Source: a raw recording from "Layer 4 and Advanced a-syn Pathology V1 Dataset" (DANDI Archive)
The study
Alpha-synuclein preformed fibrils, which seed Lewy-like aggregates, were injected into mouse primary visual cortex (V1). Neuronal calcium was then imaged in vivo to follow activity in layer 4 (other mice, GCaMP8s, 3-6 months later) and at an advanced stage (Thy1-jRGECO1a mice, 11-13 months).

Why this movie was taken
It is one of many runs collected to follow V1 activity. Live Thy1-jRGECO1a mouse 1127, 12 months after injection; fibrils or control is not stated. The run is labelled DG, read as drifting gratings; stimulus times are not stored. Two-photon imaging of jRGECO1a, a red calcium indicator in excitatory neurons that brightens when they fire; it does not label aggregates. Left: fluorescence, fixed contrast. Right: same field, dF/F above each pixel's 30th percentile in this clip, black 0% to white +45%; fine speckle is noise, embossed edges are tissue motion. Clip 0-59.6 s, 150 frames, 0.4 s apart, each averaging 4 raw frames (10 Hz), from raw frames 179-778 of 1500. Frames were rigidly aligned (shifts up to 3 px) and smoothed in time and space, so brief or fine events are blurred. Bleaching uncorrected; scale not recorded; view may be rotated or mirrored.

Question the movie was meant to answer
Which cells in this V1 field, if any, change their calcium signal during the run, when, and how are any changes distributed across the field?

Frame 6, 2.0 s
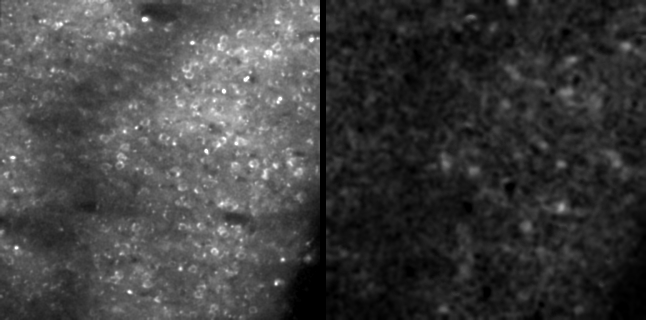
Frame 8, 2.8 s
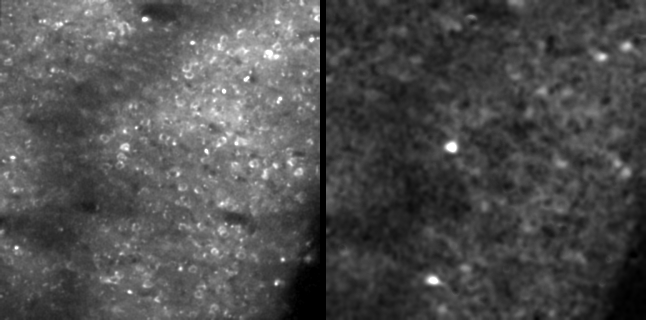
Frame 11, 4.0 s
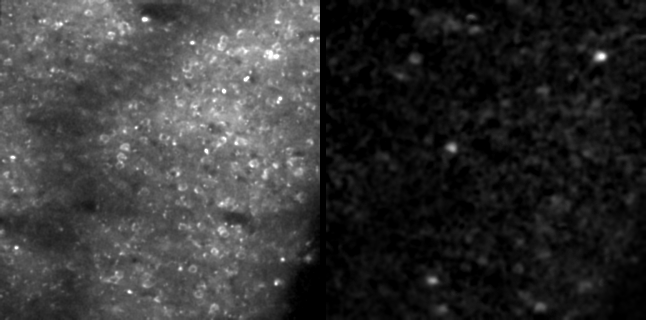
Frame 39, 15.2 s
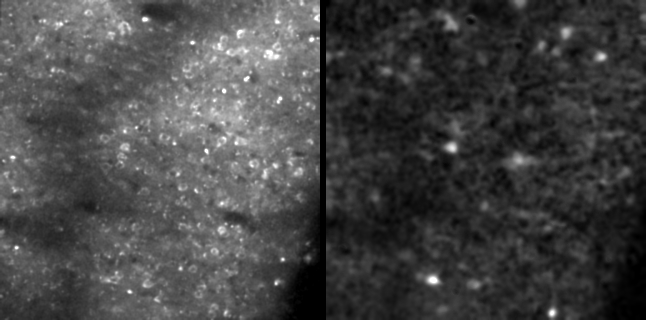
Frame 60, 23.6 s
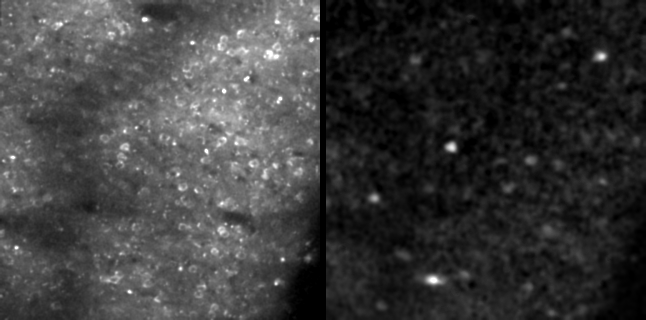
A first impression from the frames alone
A neuron that is repeatedly raised in the quiet troughs between population bursts. Seen in frames: what appears to be the same soma is raised at 1.6-2.0, 4.8, 16.8, 49.2 and weakly 56.0 s (possibly 20.4 s), mostly while the field is near or below baseline. At 4.8 and 49.2 s it is the clearest spot in the field. It is not prominent in the displayed burst peaks. The events at 16.8 and 49.2 s are close to 32 s apart, but there is no clear event at 37.2 s to match 4.8 s. Inference: it may respond to stimulus offset or a blank interval, prefer another phase, or be suppressed by the grating. A cell with little neuropil overlay would also stand out in a dip, but a rise well above its own baseline as at 4.8 s needs more than that. The notes describe only the neighbour below the dark-band cell as off-beat.

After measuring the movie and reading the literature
One neuron fires between the field's shared bursts
In mouse visual cortex, where activity across the field rises together about every 4 seconds, one neuron brightened in 11 of 15 cycles but not during the shared peaks, and one minute of film without stimulus times cannot tell whether the stimulus or chance sets its timing.

The stimulus test this finding needs cannot be run: grating times are not stored, and only 15 cycles of the run are available. What follows is about one cell.

Almost everything in this patch of visual cortex brightens together every 4.0 s; that rhythm carries 64% of the variance of whole-field fluorescence. One small soma does not follow it. The first reader's sightings fall on the same cell within 1-2 pixels. It brightens by 11-33% at those times while the field is within about 5% of baseline. The reader saw about half of the events: there are 14, and 11 of 15 cycles contain one above 8%. None of the 45 frames around the burst peak exceeds 8%, although two frames on the rising flank do. A few events ride on a small shoulder, not the deepest trough.

The events are real. Motion is at most 0.4 pixel and re-registration leaves them unchanged. Neuropil subtraction does not create the pattern: without it this is the only one of 1,659 spots in six movies with a negative correlation with its field, -0.08. That value is near zero, so it shows lack of coupling, not opposition. No other spot in the six movies met the same off-burst criterion, though several came within one cycle of it.

Whether the timing is locked is less certain. Random shifts within cycles give p of about 0.001 with subtraction and 0.005 without, and both halves of the clip prefer the same phase. But shuffling intervals between events gives 0.052, several half-clip tests miss 0.05, the correlation with the field is no lower than that of shifted traces, and the cell was picked from 269. A 15-cycle excerpt could show such a preference by chance.

The best account is ordinary. V1 cells respond in different epochs of a stimulus cycle; 21 other spots here lead the field by 0.6-1.3 s. This cell looks like the far end of that spread, with irregular firing. Offset, blank or other-phase responses remain inference. Chance timing in a loosely coupled cell is the main rival. Active suppression is possible but poorly supported: the uncorrected signal at burst peaks averages -0.5%, and event size does not follow burst size. The nearest paper opened reports suppression by contrast as mostly a VIP-interneuron property and rare in pyramidal lines; weakly coupled 'soloists' are also known. All that is left as new is one more example. The fibril question cannot be asked, since treatment is unstated. No source paper was found.

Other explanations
1. Loosely coupled 'soloist' missing the bursts by chance: about 25%. For: the interval-shuffle, circular-shift and multiple-testing results above; 4 of 15 cycles without an event. Against: 0 of 14 events in the burst window, with the same phase in both halves.
2. Excitatory cell actively suppressed by the grating or the burst: about 10%. For: subtracted trace lowest (-5 to -6%) at phase 3.2-3.6 s; the unsubtracted trace is also low there (-2.9, -5.5%). Against: unsubtracted signal at the 15 field peaks averages -0.5%; event size unrelated to preceding burst (rho -0.13), following burst (0.15) or trough depth (-0.19), all p>0.5; rare in pyramidal lines.
3. Motion, subtraction artefact or merged somata: under 5%; see checks.
4. Effect of fibrils: cannot be assessed; treatment unknown.

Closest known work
Nearest: PMC7591255 (opened), two-photon imaging of mouse V1 with gratings. It cites 1-5% of neurons as suppressed by contrast, and finds this in VIP interneurons but rarely in other lines, pyramidal included. Same: a cell quiet when gratings drive the rest. Differs: known stimulus and blank times; suppression is not shown here. What is left as new is only one example in a Thy1-jRGECO1a mouse.
PMC13171287 (opened): macaque V1/V4, choristers and soloists as a continuum. Same: weak population coupling. Differs: species, spikes, task.
PMC6181368 (opened): Thy1-jRGECO1a V1 gratings; tests for increases during the stimulus; no off-phase cell in the passages read.
PMC8643497 (opened): striatal fibril seeding, S1; raised whisking-associated correlations; no off-beat cell in the passages read.
PMC5519560 and PMC7092962 (opened): passages read do not describe this.

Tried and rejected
Processing: 0.4 s frames with 1-2-1 smoothing widen events and can hide brief burst-time firing, but symmetric smoothing does not move their phase (inference); the per-pixel baseline of the right panel is not used, as traces come from the fluorescence panel. The excerpt (600 of 1500 frames, 15 cycles) could have produced an apparent phase preference; this is not excluded. Single-plane imaging cannot exclude out-of-focus processes.
Motion: at most 0.4 px, events survive. Neuropil factor 0 to 1.3 and other soma and ring sizes: same off-burst timing. Burst-window deficit: 30% of circular shifts as low, uninformative or against, as the trace is itself roughly periodic. Scaling with burst size: none. Direction sequence: autocorrelation 0.30 at 32 s, 0.54 at 44 s, inconclusive. Similar cells: best partner r=0.41, against median 0.39 for shifted traces. A first count across movies missed the target because its window began one frame too early; corrected in a check. Positive control: regular burst cells seen, and 149 of 269 spots locked at p<.01.

